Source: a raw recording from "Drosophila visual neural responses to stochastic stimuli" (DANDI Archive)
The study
The authors alter ion channel expression in single cell types of the fruit fly motion-detection circuit and ask how the timing of excitatory and inhibitory inputs relates to the speed tuning of the direction-selective T4 (light edges) and T5 (dark edges) neurons. Mi1 is one of the excitatory inputs to T4.

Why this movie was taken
It is one recording of many, from flies with different manipulations and their controls. By its label (T4T5_GC6f_Mi1) this female is a genetic control: Mi1 driver, no manipulation. The optic lobe of the living fly is imaged by two-photon microscopy (930 nm); T4 and T5 carry GCaMP6f, brighter when calcium rises. Left: fluorescence, fixed contrast. Right: dF/F against each pixel's 25th percentile in the clip, -76.4% (black) to +520.8% (white), dim pixels damped. The clip covers 0 to 59.69 s, the first 780 of 11199 raw frames, 4 averaged per frame (about 0.31 s; 13 Hz imaging rate assumed, though a series header says 3 Hz). Visual stimuli were used in the session, but their content and timing here are not stored. Frames appear already motion-corrected; 51 raw frames were moved back, so black margins and jumps can occur. Stripes or uniform flicker are probably stray stimulus light. Scale not recorded; the view may be rotated or mirrored.

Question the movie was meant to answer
Does calcium in T4 and T5 neurons of this control fly change during the session, and if so where and when?

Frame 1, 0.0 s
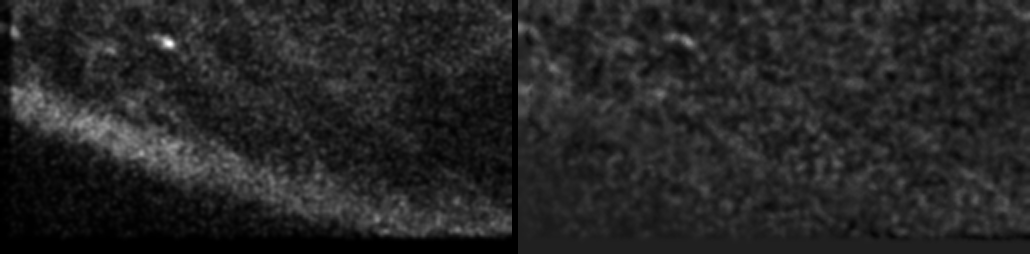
T4 and T5 are the first strongly direction-selective neurons in the fly's motion pathway. From other work, T4 dendrites lie in the innermost medulla layer and compare inputs from neighbouring points in visual space: Mi1 and Tm3 supply fast excitation, Mi9 glutamatergic inhibition that light relieves, and Mi4 and C3 GABAergic inhibition. T5 makes the equivalent computation for dark edges in the lobula, mainly from Tm cell inputs. Both send axons to the lobula plate, where four layers each represent one motion direction. The study asks whether the relative timing of these inputs sets speed tuning; this fly, with its Mi1 driver but no channel manipulation, provides the unaltered reference.

GCaMP6f reports calcium entering T4 and T5 as they depolarise. At this moment the population appears close to rest: the labelled neurites form a continuous, moderately fluorescent oblique band, probably a sheet of neuropil packed with T4/T5 processes, though its identity cannot be fixed from this view, yet dF/F along it stays low and grainy. The small bright spot outside the band shows only a faint dF/F rise, so most of its brightness is probably standing fluorescence, perhaps a neurite or cell body. The close-up's weak patches are compatible with photon noise, and no coordinated response is evident.

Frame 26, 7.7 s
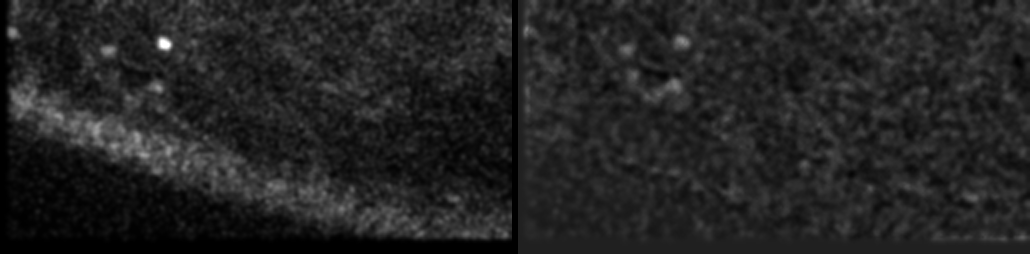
T4 and T5 still show no coordinated calcium response. The oblique band of labelled processes keeps about the same fluorescence throughout these 7.7 s, and its dF/F stays low and grainy. Either no stimulus effectively drove these cells, or their responses were too small, brief or sparse to stand out after averaging about 0.31 s per frame. Resting neurons still contain some calcium and GCaMP6f has baseline fluorescence, so a visible band does not imply activity.

The exception is a small group of compact structures beside the band, possibly neurites or cell bodies seen in cross-section. The brightest persists throughout, which supports mainly standing fluorescence; its neighbours appear faintly and intermittently, then stand out together at 7.7 s with a modest dF/F rise. A local calcium increase could do this, but slight brain movement through the focal plane is at least as likely, because they also become sharper. Whether the rise lasts will help decide.

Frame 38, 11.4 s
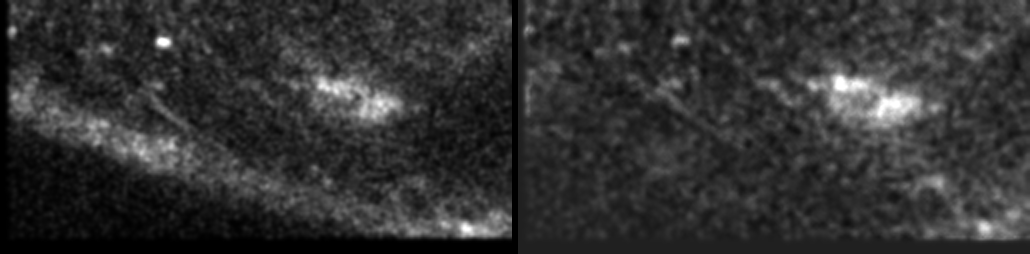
A light edge is probably starting to cross the fly's view, with local groups of T4/T5 processes responding in turn. Since about 8.3 s a haze over unlabelled tissue has been rising, as stray light would if the screen brightened; the stimulus itself is not stored. From 8.9 to 10.5 s the band's near half brightens to nearly twice its resting level, and thin neurites light up beside it. As that fades, a patch well away from the band appears at 11.1 s and by 11.4 s is a very bright, two-lobed structure, while the band's far end starts to brighten. Steep, local rises like these fit calcium entering neighbouring columns as an edge reaches their receptive fields. The patch could be axon terminals and the band a dendritic layer, though neither can be named yet.

Movement explains this poorly. The persistent spot keeps its place and brightness throughout, so the focal plane hardly changes. In addition, a second Mi1 control fly brightens locally at the same times after the session start, which a shared stimulus would produce and independent brain movements would not.

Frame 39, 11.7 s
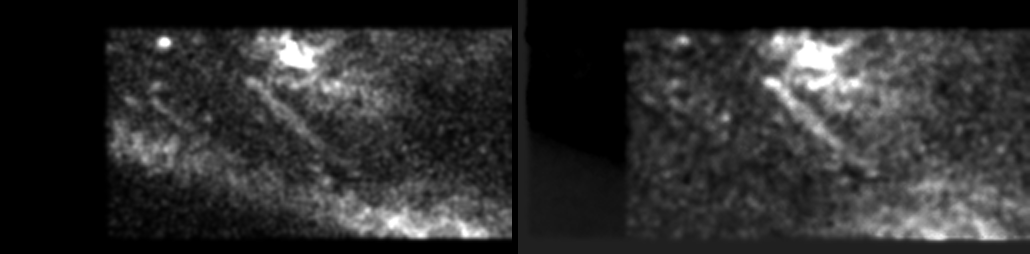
Calcium activity is passing from one group of T4/T5 processes to the next. In 0.3 s the band's far end rises to about three times its resting signal, while its nearer part stays at rest. The two-lobed patch gives way to a brighter branched structure closer to the band's near side, and a long, straight neurite lights up beside it. Neurites cannot grow that fast, but calcium can make one visible that was too dim to see at rest, and an edge sweeping over the eye would recruit neighbouring columns in just this stepwise way.

The wide empty margins look like a large tissue jump, but they are weak evidence of one. Once the frame is restored, the persistent spot lies where it was and is just as bright, which a tilt or refocus would have changed. The lost strip also runs roughly along the band's own axis, as if automatic alignment had followed the newly bright stretch instead of the tissue. A small real movement cannot be excluded, yet most of this change is probably neural activity.

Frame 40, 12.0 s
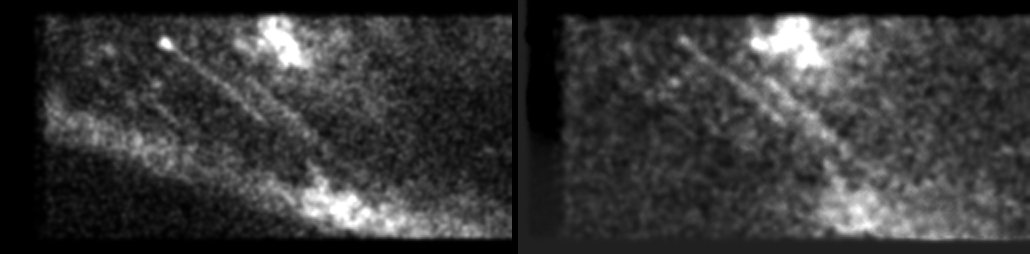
The activity keeps moving along the T4/T5 array and is lighting up how these neurons are laid out. The band's bright stretch has moved toward the near end and is now at its strongest, more than three times its resting signal, while the rest of the band stays at rest. A thin, straight neurite runs from near the persistent spot toward that stretch, with a second, roughly parallel one beside it. From other work, each T4 cell sends a fibre through the second optic chiasm, linking its dendrites in the innermost medulla layer to the lobula plate (PMC6797552), and these strands may be such fibres filled with calcium.

The branched structure stays very bright but has shifted toward the near side too. That is what successive terminal arbors would do if columns fired in order, since these neuropils keep a map of visual space. The persistent spot does not brighten with the neurite touching it, so it may belong to a different process crossing the imaging plane.

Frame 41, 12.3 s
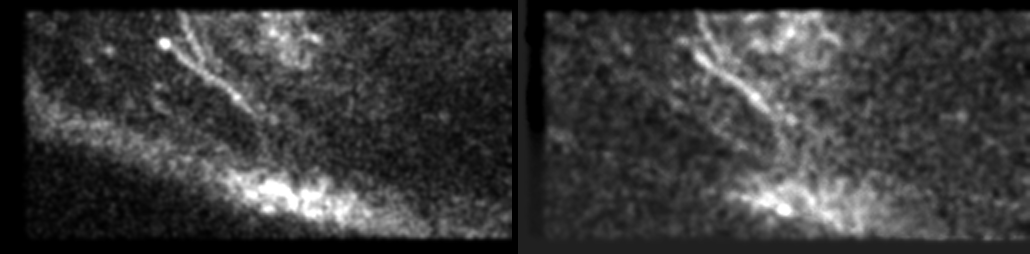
The next set of T4/T5 columns is now active, and their fibres show how they reach the neuropil. The neurite near the persistent spot is brighter and slightly curved, and a second one meets it in a Y. That could be a true branch or two fibres overlapping within the depth of the optical section. Beyond the Y, a faint continuation runs toward the band's brightest stretch, so the active fibres probably enter the band at the place that is active with them.

That bright stretch has again stepped toward the near end, with a loop-like texture suggesting separate arbors. The strand farther out has gone and the branched structure has dimmed, as expected when the columns that were excited first fall silent. Fibres, arbor and band changing in step could also come from a moving section, but the band's near part and the persistent spot stay where they were at unchanged brightness. Calcium spreading through neighbouring columns is therefore the better explanation.

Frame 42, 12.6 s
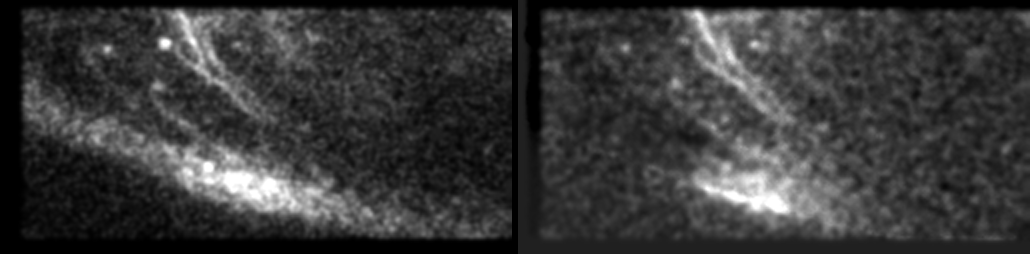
The wave of activity has moved another step along the band, and the Y now looks like two T4/T5 fibres lying close together. Beyond the point where they seemed to merge at 12.3 s, two strands run side by side toward the band with a narrow gap between them. That favours bundled or overlapping neurites over a true branch. The persistent spot stands slightly apart from them, which fits its being a separate process.

The brightest stretch has again moved toward the near end and the part that led at 12.3 s is dimming, as neighbouring columns would if their receptive fields were crossed in order. The strongest dF/F is a narrow streak along the band's outer edge, where resting signal is low and any rise looks large. The middle of the band also reaches about three times its resting signal, so slight displacement of an edge cannot explain the rise. The branched structure has almost vanished, as the arbors of columns already passed should.

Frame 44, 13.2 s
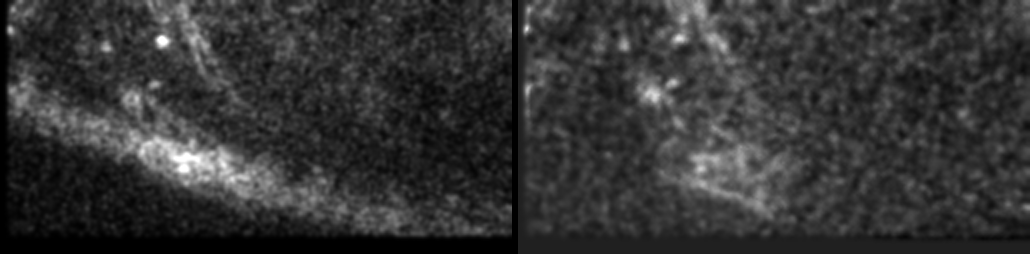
The sweep through the T4/T5 columns is ending and the last active stretch of the band is losing calcium in place. Since 12.0 s, sites along the band have peaked one after another toward the near end; the one that peaked at 12.9 s now fades without moving, its dF/F down by more than a quarter in 0.3 s. GCaMP6f is quick enough to follow such a decline. The outer-edge streak thins with it, and a loop-like pattern dims roughly where it was.

The paired fibres shorten and dim over the same 0.6 s. They remain two separate strands, supporting bundled neurites over a branch. Because the persistent spot keeps its brightness, the fibres are probably becoming invisible as their calcium falls, since leaving focus should have dimmed the spot as well.

A small patch beside the band's near part appears at 13.2 s. It lies ahead of the fading stretch, so it may be the next neurite or arbor to be recruited.

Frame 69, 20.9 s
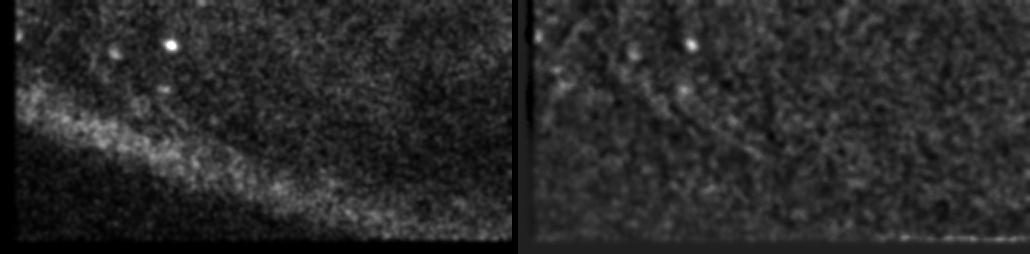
T4 and T5 return to near their resting signal and stay there although the screen probably remains bright. The band's last active stretch falls to about a third of its peak by 13.5 s and close to rest by 14 s. The patch beside the band is brightest at 13.5 s and fades over the next second, so it was probably the tail of the same wave. The paired fibres disappear while the persistent spot keeps its brightness, so they probably dimmed because their calcium fell and did not leave focus.

The haze over unlabelled tissue stays high and steady from about 14 to 21 s, about half as strong again as before the response. If it is stray stimulus light, steady brightness does not hold these cells active, as expected of neurons that detect moving edges. A similar small rise across the band is probably the same light.

A thin process between the spots and the band is visible at 17.2 s and, more or less clearly, through 20.9 s. It is probably a slender T4/T5 neurite at resting fluorescence, seen better through slow drift.

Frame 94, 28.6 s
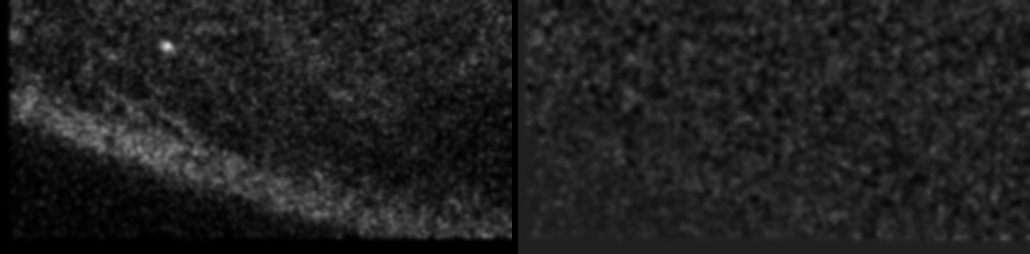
A second wave crosses T4/T5 processes, this time almost sparing the band. The haze over unlabelled tissue falls from about 22 to 27 s, so a dark edge is probably passing. Small patches appear well away from the band at 23.1 s and become a chain of very bright, compact structures at 23.4 s, then a star-shaped cluster that moves toward the near side and fades by about 25 s. Oblique neurites light up near the persistent spot, which stays put and keeps its brightness. Successive arbors lighting in order would replace one bright structure with another like this; the dark strip along one edge does not require the tissue to have moved.

The band follows in the same order but reaches only about 0.6 dF/F, against more than 2 at 12 s, and its near part rises faintly at 24.6 to 25.8 s. That would make sense if the band holds mainly T4 dendrites, driven by light edges, while T5 supplies most of this response.

The strand beside the band at 27.4 and 28.6 s has little dF/F, so it is probably resting fluorescence.

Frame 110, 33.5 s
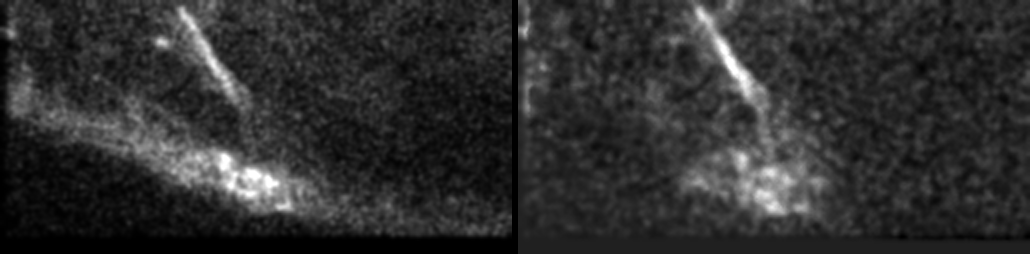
After about four quiet seconds a third wave begins, now starting in the middle of the T4/T5 band. The haze over unlabelled tissue starts rising at about 32.3 s, so another light edge is probably entering. At 32.9 s thin neurites and one stretch of the band brighten, by 33.2 s two strands reach a loop-shaped cluster in the band, and at 33.5 s a straight neurite leads to a patch at about three times its resting signal. Fibre and arbor filling together supports the idea that such fibres enter the band where their own columns lie.

The active stretch is already stepping toward the far end, the reverse of the order at 12 s, as an edge moving the opposite way would cause. Band away from this stretch stays at rest, and the persistent spot keeps about its earlier place and brightness, so a tilted section is not needed. A second spot near the edge through 32.6 s still suggests slow sideways drift.

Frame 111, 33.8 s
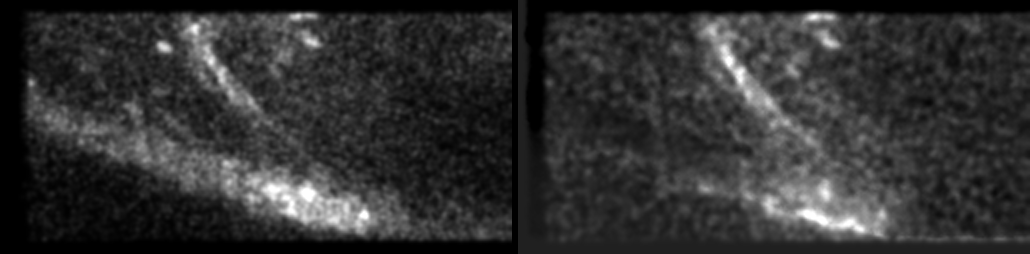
The active group of T4/T5 columns has moved on toward the band's far end. In 0.3 s the straight neurite is replaced by a broader, fainter, curved one. A fibre could not rebend that fast, so this is probably a neighbouring fibre, or several, filling with calcium as the first one fades. Compact structures also brighten beyond it, where the first terminal arbors of this wave may lie.

The band's bright stretch has shifted the same way and still reaches about three times its resting signal, and the fibre's faint continuation points to it. Their shifting together strengthens the idea that these fibres enter the band at its active part. The strongest dF/F again hugs the outer edge, where resting signal is low, but the whole thickness of the band rises there.

The new margins do not show that the tissue moved: the persistent spot is nearly in its old place with similar brightness, and the rest of the band is at rest. Automatic alignment may again have followed the bright stretch.

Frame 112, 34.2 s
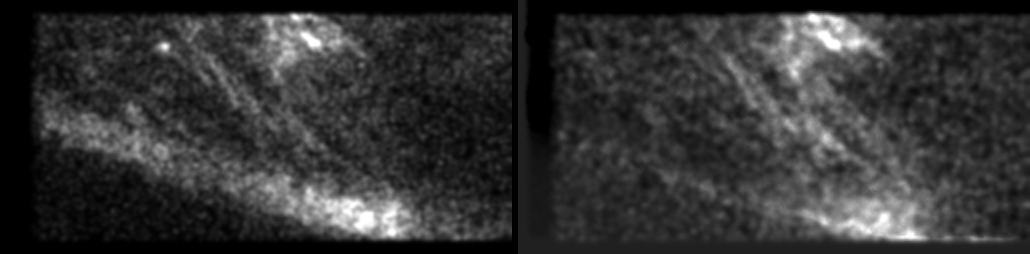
The wave continues toward the far end, and several neighbouring T4/T5 fibres are active together. In place of the broad fibre of 33.8 s, at least two thinner, dimmer strands run roughly parallel toward the band, as the apparent Y resolved into separate strands near 12.6 s. That fits a bundle whose members belong to successive columns. The compact structures beyond them have become a very bright, branched arbor, while the persistent spot stays nearly in place.

The band's bright stretch has moved farther out and reaches its highest signal of this wave, having covered about a third of the visible band in 1.2 s. Near 12 s the same structures lit in the opposite order: first the arbor and far end, then the near part. A stimulus returning in the other direction would reverse the order like this in a columnar map. The empty margin widens as the bright stretch moves outward, as it narrowed when the stretch moved inward before, so it probably follows the activity and not the tissue.

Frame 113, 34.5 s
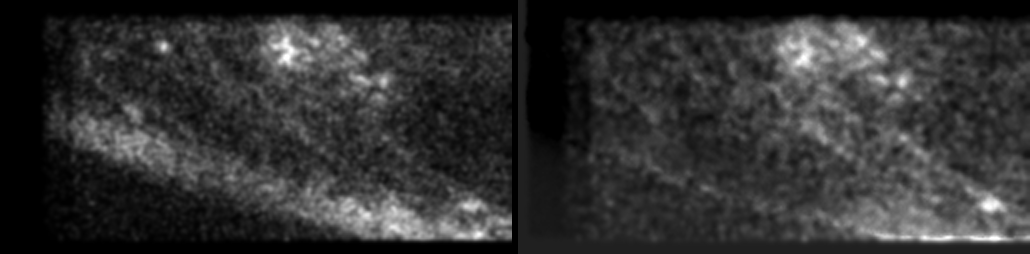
The most distant T4/T5 columns in view are now active. The paired strands of 34.2 s have nearly gone, while a thin, beaded fibre lies farther along, ending in a bright, compact swelling beside the band's far end, where nothing distinct showed 0.3 s earlier. The swelling could be where the fibre widens into an arbor, or a small cluster of processes in cross-section.

Since 32.9 s the fibres in view and the band's brightest stretch have moved together to the far end, each fibre lighting with the part of the neuropil it points to. That is what an array of parallel, columnar neurons should do when excited in sequence. Their signal also falls where the wave has passed: the stretch that led at 33.8 s has lost more than half its rise. The bright arbor has become a clustered chain resembling that at 23.4 s, so the same terminals may serve both kinds of response.

The intense dF/F line along the tissue's lower border is an edge effect and says nothing about activity.

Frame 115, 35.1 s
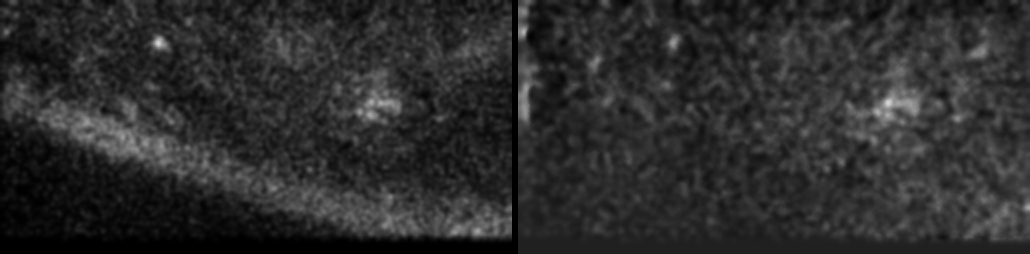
The wave has reached the end of the visible T4/T5 array, and calcium is falling in its wake. The band's far stretch loses most of its rise over 0.9 s, from 2.3 at 34.2 s to about 0.4 dF/F at 35.1 s, declining in place, and the beaded fibre is gone by 35.1 s. The persistent spot stays visible throughout, so fibres and band are dimming because activity has moved on, not because the tissue left focus. The margin closes as the bright signal disappears, again as if alignment had followed it.

Away from the band, the bright arbor dims first and a diffuse cluster lights beyond it, leaving one soft patch at 35.1 s. Activity among these probable terminals thus also moved outward, opposite to its path between 23.4 and 24.6 s, when the cluster moved inward. The patch is still active when the band has nearly recovered, as might happen if it belongs to the last columns reached or if calcium clears more slowly in terminals.

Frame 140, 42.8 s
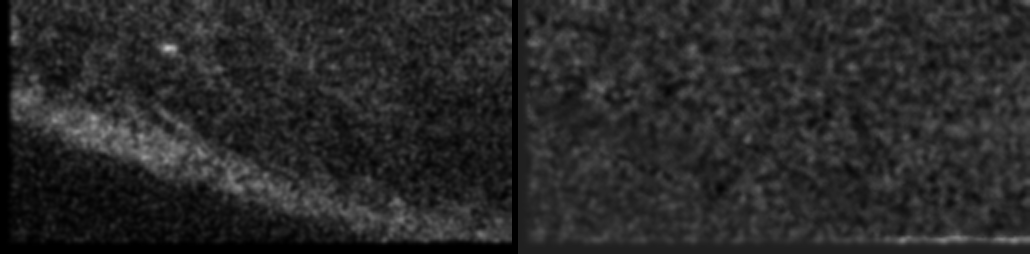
The same light-edge response probably ends in the near half of the T4/T5 band, after which the population rests. From 36.0 to 36.6 s the near half brightens to about twice its resting signal, with short neurites beside it. By 36.9 s a compact cluster at the near end joins in; it stays bright through 37.8 s and fades in place by 38.8 s. The persistent spot keeps its place with only modest flicker, so this too is calcium, with columns activated in turn. At 9 to 10.5 s the near half led and the sweep along the band followed; here it comes after, so the whole sequence is reversed, as expected for an edge moving the other way.

The soft patch left at 35.1 s had faded by 35.7 s. From 40.3 to 42.8 s dF/F in the tissue is low and grainy while the haze over unlabelled tissue stays high, so steady light again fails to keep the cells active. A strand beside the band at 42.8 s has little dF/F and is probably resting fluorescence.

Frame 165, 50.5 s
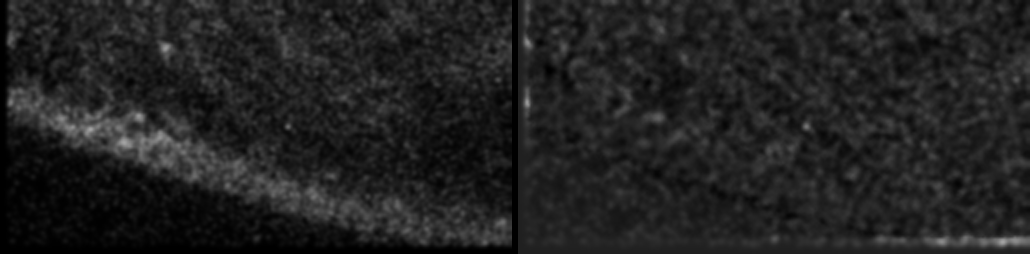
A second dark-edge response probably crosses T4/T5 here, again sparing most of the band. The haze over unlabelled tissue falls from about 45 to 49 s. At 45.2 s a compact spot brightens beside the persistent one, followed by curved neurites at 45.8 s, loops and branches at 46.2 to 46.5 s and a bright patch with a diffuse halo at 46.8 s, then fainter patches farther out at 47.1 s. Activity therefore moves from the near side to the far side, opposite to the wave of 23.4 to 24.6 s, and has gone by about 48 s.

The band rises only weakly and in the same order, to about 0.45 dF/F, against more than 2 with light edges. This repeats the division seen near 24 s, and fits a band of T4 dendrites with T5 carrying the dark-edge signal elsewhere. The wide margins at 46.5 and 46.8 s again come without a matching shift of the tissue.

The persistent spot is slowly fading, so some focal drift is real. The small clusters on the band's near part at 50.5 s show only slight dF/F, so they are probably standing fluorescence.

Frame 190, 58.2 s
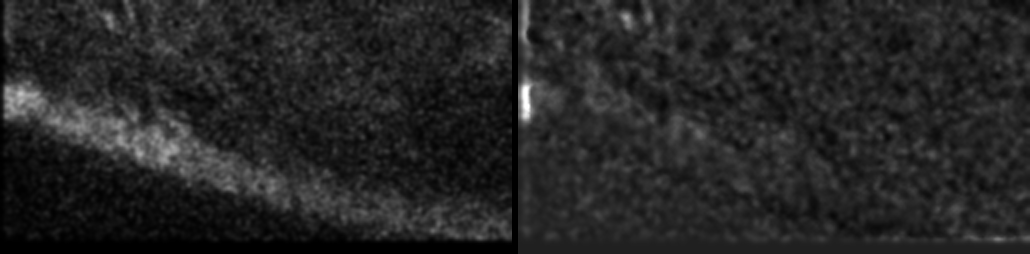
T4 and T5 rest for about six seconds in what is probably darkness, and then a new light-edge response begins. Through 56.9 s the band shows no shared or lasting calcium rise and the haze over unlabelled tissue stays low. The persistent spot fades from view and a thin strand runs obliquely toward the band at 52.9 s, both consistent with slow drift through focus. The faint dF/F line along the band's inner edge at 55.7 and 56.9 s is probably drift too, since a slight displacement carries labelled neuropil into dimmer surroundings.

From about 57 s the haze rises, and at 57.5 s the band's near half brightens to about 0.4 dF/F. By 58.2 s the signal has shifted to the near end, with short, parallel neurites near where the spot had been. This is the place and timing at which the response before the first sweep began, 48 s earlier, when the near half rose at 8.9 to 10.5 s. It is weaker now, possibly because the drift has changed which processes lie in the plane. A response of a local group of T4 columns is the likeliest cause.

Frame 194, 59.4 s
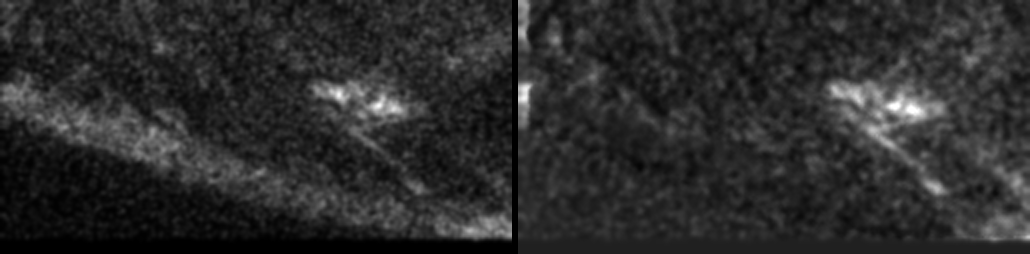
The main sweep through T4/T5 columns starts again, lighting an arbor and a fibre running toward the band. A faint patch appears away from the band at 59.1 s; 0.3 s later it is a bright, branched arbor, with a straight fibre leaving it and ending in a small swelling near the band's far end, which also starts to brighten. This is the arrangement expected of T4 cells, whose dendrites lie in the innermost medulla layer and whose axons end in the lobula plate (PMC6338461), although continuity into the band is not resolved.

The whole sequence repeats the one 48 s earlier: near half of the band first, then this patch at the same place as at 11.1 to 11.4 s, then the far end. Other flies also respond at this moment, so a repeating stimulus is a much better explanation than movement. The near-end brightening of 58.2 s had faded before the arbor appeared and was probably the first part of the same response, with the edge crossing another part of the visual field. The rest of the band stays at rest, since only columns the edge has reached should respond.

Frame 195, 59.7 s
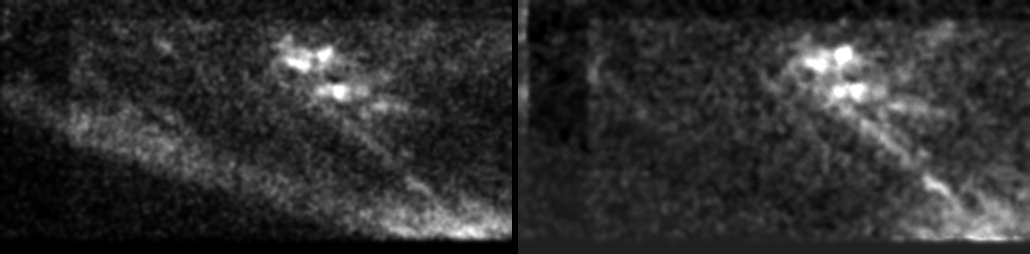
The wave advances as the clip ends, passing through new T4/T5 arbors while the band's far end fills with calcium. Within 0.3 s the branched arbor is replaced by several very bright, compact bodies nearer the band's near side, perhaps varicosities or terminals of the next columns. The fibre persists but is broader and more diffuse, possibly several neurites active together. Its swelling stays near the band's far end, and faint signal now continues from there into the brightening neuropil, strengthening the idea that these fibres enter the band. The far end has already roughly doubled its resting signal, matching 11.7 s. The margins are only dim here, so just some of the averaged raw frames were shifted, and the visible band keeps its place.

Across the clip, T4/T5 activity is local, brief and ordered: waves run far to near around 12 and 24 s, near to far around 34 and 47 s, and the first begins again now. The strong band responses come as the haze brightens and the weak ones as it darkens, as expected if the band is mainly T4 dendrites.

